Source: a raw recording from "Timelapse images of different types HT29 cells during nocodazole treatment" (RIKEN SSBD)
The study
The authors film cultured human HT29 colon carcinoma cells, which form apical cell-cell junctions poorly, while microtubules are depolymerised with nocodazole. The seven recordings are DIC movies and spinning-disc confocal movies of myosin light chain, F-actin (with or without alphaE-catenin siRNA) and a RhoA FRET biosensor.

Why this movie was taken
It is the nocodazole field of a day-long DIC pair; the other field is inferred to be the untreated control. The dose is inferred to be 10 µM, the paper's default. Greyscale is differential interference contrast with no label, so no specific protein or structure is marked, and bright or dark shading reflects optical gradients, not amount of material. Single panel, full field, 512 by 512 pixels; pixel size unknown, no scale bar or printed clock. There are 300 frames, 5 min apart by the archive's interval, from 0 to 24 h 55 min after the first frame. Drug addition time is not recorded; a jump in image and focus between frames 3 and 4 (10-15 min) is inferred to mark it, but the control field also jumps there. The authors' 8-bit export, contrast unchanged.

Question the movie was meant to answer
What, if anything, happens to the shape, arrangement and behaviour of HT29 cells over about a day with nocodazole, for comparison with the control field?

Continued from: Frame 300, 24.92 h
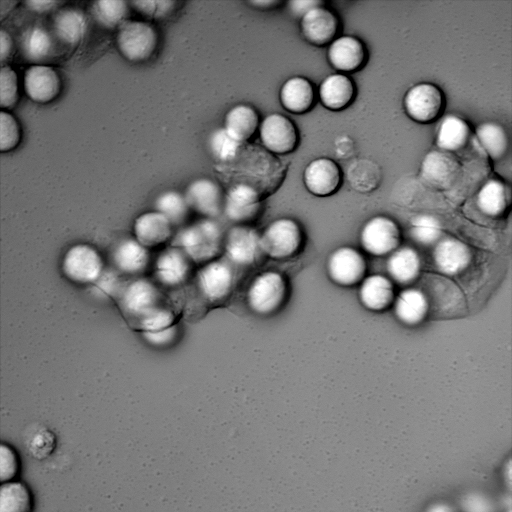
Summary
HT29 islands hold together by balancing cell–cell adhesion and substrate grip against cortical tension. At 0–0.17 h most cells were flat and in interphase, and at least one probably divided. After the probable drug addition (10–15 min), the islands' margins blebbed briefly and the islands became smooth, cohesive sheets, mostly within half an hour, probably through RhoA–myosin activation after microtubule loss.

Flat cells then rounded one after another. Spheres rose from about 17 at 6.6 h to 25 at 9.75 h and 45 at 14.4 h, a few by drifting in, then levelled off near 50. None clearly divided, as expected if cells enter mitosis but cannot build spindles. That most cells rounded within a day fits passage through roughly one cell cycle.

Each rounding cell gave up spread area, so tension tore the sheets, at first locally (3.4–6.6 h), then extensively (11–14.4 h). From about 18 h, the remaining contacts pulled spheres into piles. Some flat cells still protruded at 24.92 h.

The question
The movie largely answers this. Flat islands (0.00 h) become smooth sheets studded with spheres (9.75 h), then torn patches (15.17 h), then mostly clustered spheres with scraps of flat cells (21.34 and 24.92 h). Successful division apparently stops, while adhesion and some protrusion persist. The paired control field differs at each step: after a similar handling jump its islands keep their raised borders, several round cells split within about an hour and their daughters flatten, and cells go from covering about three quarters of the field to 86%.

The cause is less certain. The drug, its timing and its dose are inferred, and each condition has one field. The treated field's focus also changed at the start, although the control's jump produced no such smoothing. DIC shows neither microtubules, chromosomes, RhoA nor junction proteins, so mitotic arrest is a strong inference, whereas RhoA-driven compaction and junction strengthening are only plausible.

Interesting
1. *Rounding is clustered, and ruptures accompany it.* Neighbours rounded close together around 10.2–11.75 h and 15.84–16.5 h. Related cells may share cell-cycle timing, or one cell's loss of grip may trigger recoil next door. The clustering is moderately certain; its cause is not. Histone and cell-cycle reporters with lineage tracking would separate mitosis from recoil; traction microscopy or laser ablation would test tension.

2. *Rounded cells stay attached and transmit force.* Five spheres shifted as a unit at 24.25–24.50 h. Adhesion probably outlasts substrate spreading, although drift or a hidden flat cell could contribute. I am fairly confident of the joint movement. Imaging E-cadherin and repeating with alphaE-catenin siRNA would test it.

3. *Cells stay round for a day with little evident death or slippage.* One sphere between the islands stayed whole and uncleaved from about 0.67 to 24.92 h, and some spheres blebbed for hours without bursting. The upper lobe's granular body, with a nucleus-like outline at 24.92 h, is more likely a flat cell uncovered than a sphere that slipped out of mitosis. The long rounding is fairly certain; that it is all mitotic is not. Chromatin, cyclin B1 and caspase reporters, followed through washout, would distinguish arrest, slippage and death.

